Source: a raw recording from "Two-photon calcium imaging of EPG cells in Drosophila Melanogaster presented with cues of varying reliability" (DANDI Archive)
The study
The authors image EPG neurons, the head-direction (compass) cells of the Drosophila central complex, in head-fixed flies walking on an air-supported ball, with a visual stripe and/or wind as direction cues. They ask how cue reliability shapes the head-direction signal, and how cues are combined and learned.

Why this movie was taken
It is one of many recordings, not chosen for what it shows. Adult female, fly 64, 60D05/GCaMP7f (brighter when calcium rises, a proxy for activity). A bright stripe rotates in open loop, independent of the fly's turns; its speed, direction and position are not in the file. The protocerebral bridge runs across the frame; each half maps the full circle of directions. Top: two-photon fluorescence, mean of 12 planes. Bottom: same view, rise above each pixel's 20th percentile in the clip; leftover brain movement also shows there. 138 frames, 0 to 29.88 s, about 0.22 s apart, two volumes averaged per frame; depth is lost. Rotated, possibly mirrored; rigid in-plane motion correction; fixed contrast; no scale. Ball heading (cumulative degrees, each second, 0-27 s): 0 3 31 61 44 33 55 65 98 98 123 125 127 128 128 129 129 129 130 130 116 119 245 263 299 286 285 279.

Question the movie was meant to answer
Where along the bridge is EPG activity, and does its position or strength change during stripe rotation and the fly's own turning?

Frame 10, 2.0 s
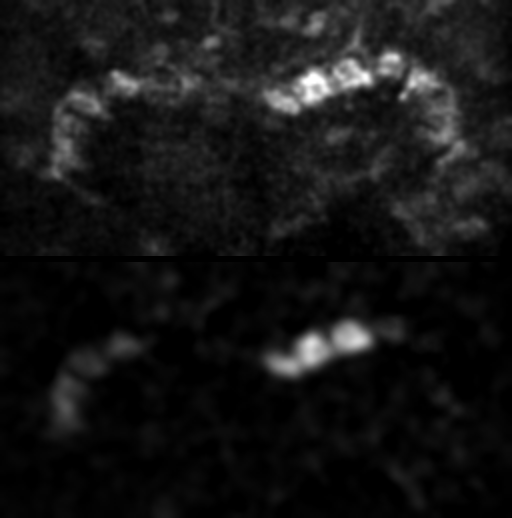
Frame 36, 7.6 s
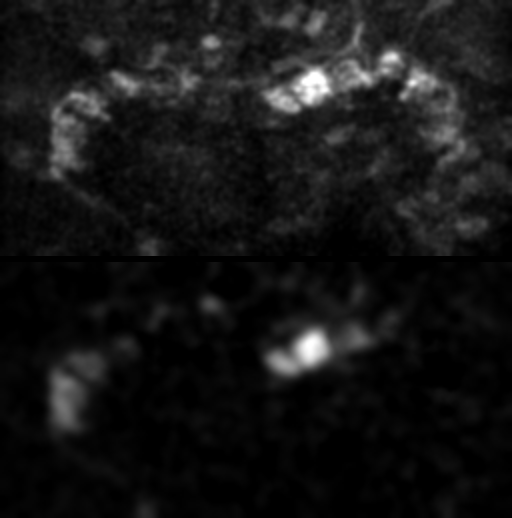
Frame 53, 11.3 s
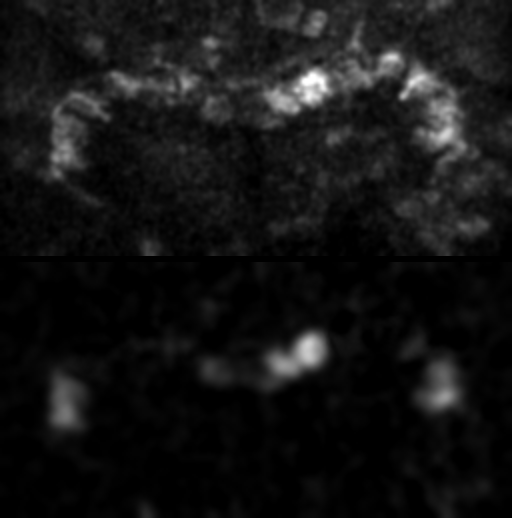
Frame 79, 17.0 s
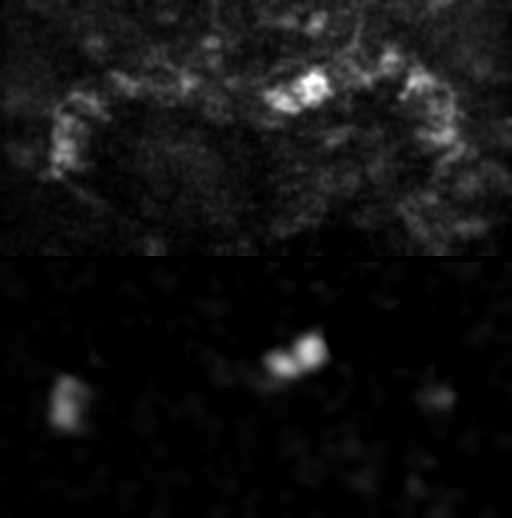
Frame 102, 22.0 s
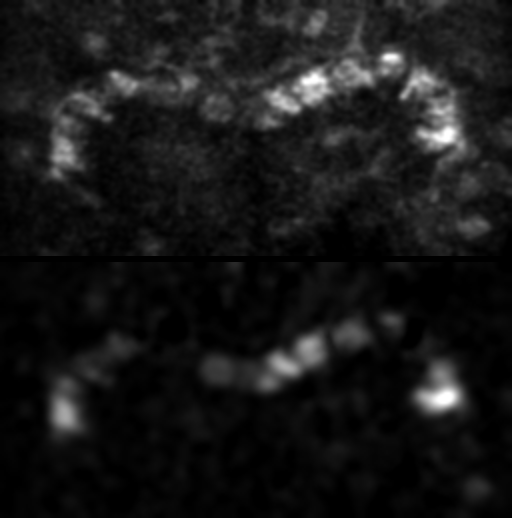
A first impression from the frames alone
A second site lights ahead of the bump before the ground between is filled. At 20.3 s the brighter half peaks at the fifth glomerulus, yet a weak separate spot is already lit at the innermost midline glomerulus while the far outer arm between them on the ring is still dark. The dimmer half has the same split, with mid-arm strong and the outer end faintly lit. At 5.0 s both halves again carry two separated peaks, closer to equal. Residual calcium or averaging of two volumes can leave signal behind a moving bump, but cannot easily put it ahead across a quiet gap. The notes describe relays and possible jumps, not this forward ignition. Inference: visual input may start a new bump at the coming heading while the old one is still held by recurrence, so some laps are hand-overs between competing bumps rather than pure travel.

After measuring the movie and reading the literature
Fly compass spot rushes, and may sometimes hop
While a bright stripe circled one fly roughly every two seconds, the activity spot in its compass usually rushed through one sector in order, but in 2 of the 30 laps scored a new spot lit across a quiet gap, and in only one of those did old and new clearly share more than one frame.

What would decide this is missing: the stripe's position and single volumes are unavailable, and I did not fit the overlap model to the two best hop episodes.

The compass neurons form a ring drawn twice along the bridge. Here the bump laps at 190 deg/s, close to the paper's fastest stripe speeds, so one frame spans about 41 degrees. Travel is uneven: activity alternates between midline and mid-arm glomeruli, and the outer arm is crossed quickly or weakly.

The reader saw a midline spot at 20.3 s with the outer arm dark. The spot is there, but the gap is largely a brightness effect. Scaled to its own range, the outer arm's inner glomerulus stands at 0.81, and the outermost, 0.25, equals the midline. Neither half has a separate peak. At 5.0 s the dip is shallow. So 0 of 2 cited moments pass in both halves. The outer arm's RG7 rises before the midline's RG2 in 14 of 15 laps, and 15 of 15 in the same fly's second movie.

Must the old bump persist? In fits including averaging and indicator decay, both cited moments need 0-0.12 s of overlap; planted overlaps were recovered within about 0.1 s. Averaging two volumes plus decay can therefore produce them, though brief overlap is not excluded. Against this, 4 of 9 fitted transitions gave 0.12-0.50 s, three near the bound, and my first, simpler plot placed the cited frames above the one-bump line.

Elsewhere, 2 of 30 laps show a clear crossing of a quiet gap. At main frame 101, during a large turn, the outermost glomerulus and midline are lit while RG7 is at 0.13; this is one frame, so averaging a hop could produce it. In the second movie, frames 116-120, RG8 climbs to 0.76 over three frames while the older site remains and RG6 stays low; the other half agrees. That is longer than averaging allows, but projection of 12 planes may mix outer-arm glomeruli, whose order is unreliable in that movie. Split peaks occur in both halves in 10 of 137 frames there, against about 2.7 expected, and 3 of 137 here. This is one fly; no other opened movie lapped fast enough to test it.

Such hops are known: a ring model reports the new bump emerging before the old disappears and cites experiments. The source paper fits one bump per time point, and I found no mention of split peaks; its Extended Data could not be viewed.

Verdict: the cited frames are most likely fast transit. Occasional hand-over under smooth rotation is possible; its visual cause and mechanism are inference.

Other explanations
1. Hand-over between competing bumps, visual ignition ahead while recurrence holds the old one. For: sister frames 116-120, the far site rises for three frames across a low gap in both halves. Against: cited frames need little or no overlap, and RG7 leads RG2 in 29 of 30 laps over the two movies. About 15% for the cited frames, about 35% for the sister episode. Visual cause untested.
2. Display illusion from unequal glomerular brightness. For: scaling removes the gap at frame 94. Contributes, about 80%; does not explain frame 101.
3. Steady single travel with indicator decay. Against: adjacent RG2 and RG3 differ by 147 deg of lap phase while RG3-RG5 span only 41 deg. Under 10%.
4. Self-motion: the fly's turn moves or broadens the bump. Frame 101 coincides with a turn; one event. About 20% for it.
5. Projection or region assignment: the mean of 12 planes may mix outer-arm glomeruli. RG8 half-rise precedes RG7 in 11 of 15 sister laps but 3 of 15 main laps (count), and their sister phases are scrambled, so the outer-arm order there is unreliable. LG1, in the other half, agrees with RG8, which argues against pure mixing. About 25% for the sister episode.
6. Brain motion: both halves agree; correction was up to 1.5 raw px in the main movie, 3.0 in the sister. Under 10%.

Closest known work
Nearest: PMC9286743 (opened in passages). Fly-like ring model; for shifts above about 90 deg 'the bump first emerges in the new location and subsequently disappears at the initial location', said to match Seelig & Jayaraman 2015 and Kim 2017 (neither opened). Same: ignition before extinction. Differs: abrupt, strong stimulation in a model. Left as new: only that this may happen under a smoothly rotating stripe, in 1-2 of 30 laps of one fly.
PMC5306390 (opened in passages): bridge spiking model in which the bump slides or jumps to cues; recounts observed jumps between identical stripes in the fly. Differs: appearing or competing cues.
PMC12321575 (source, opened): cue shifts and rotating stripe; no two-site analysis seen.
PMC10060160 (abstract opening only): mammalian head-direction populations during reorientation; other animal.
PMC12724720 (opened by keyword): nothing relevant in the passage returned.

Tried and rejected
Raw display reading of frame 94 (gap disappears with per-glomerulus scaling). Steady rotation. Old-versus-new plot: frames 24, 94 and 95 lie above the one-bump line, which favours overlap, but that filter forces equal rise and decay, so I replaced it with fast rise and slow decay plus a planted-overlap control. Overlaps of 0.4-0.5 s at main frames 51 and 121 and sister 17 go against the simple reading; they ran at or near the upper bound, in laps where the outer arm was travelled more slowly, so I do not count them either way. The sister movie's shifted-half null was cut off in the output; only the arithmetic expectation is given. Not run: overlap fit at main 101 and sister 116-120, 180-deg hop simulation of the double-peak count. Cannot be run: stripe alignment, unaveraged volumes.

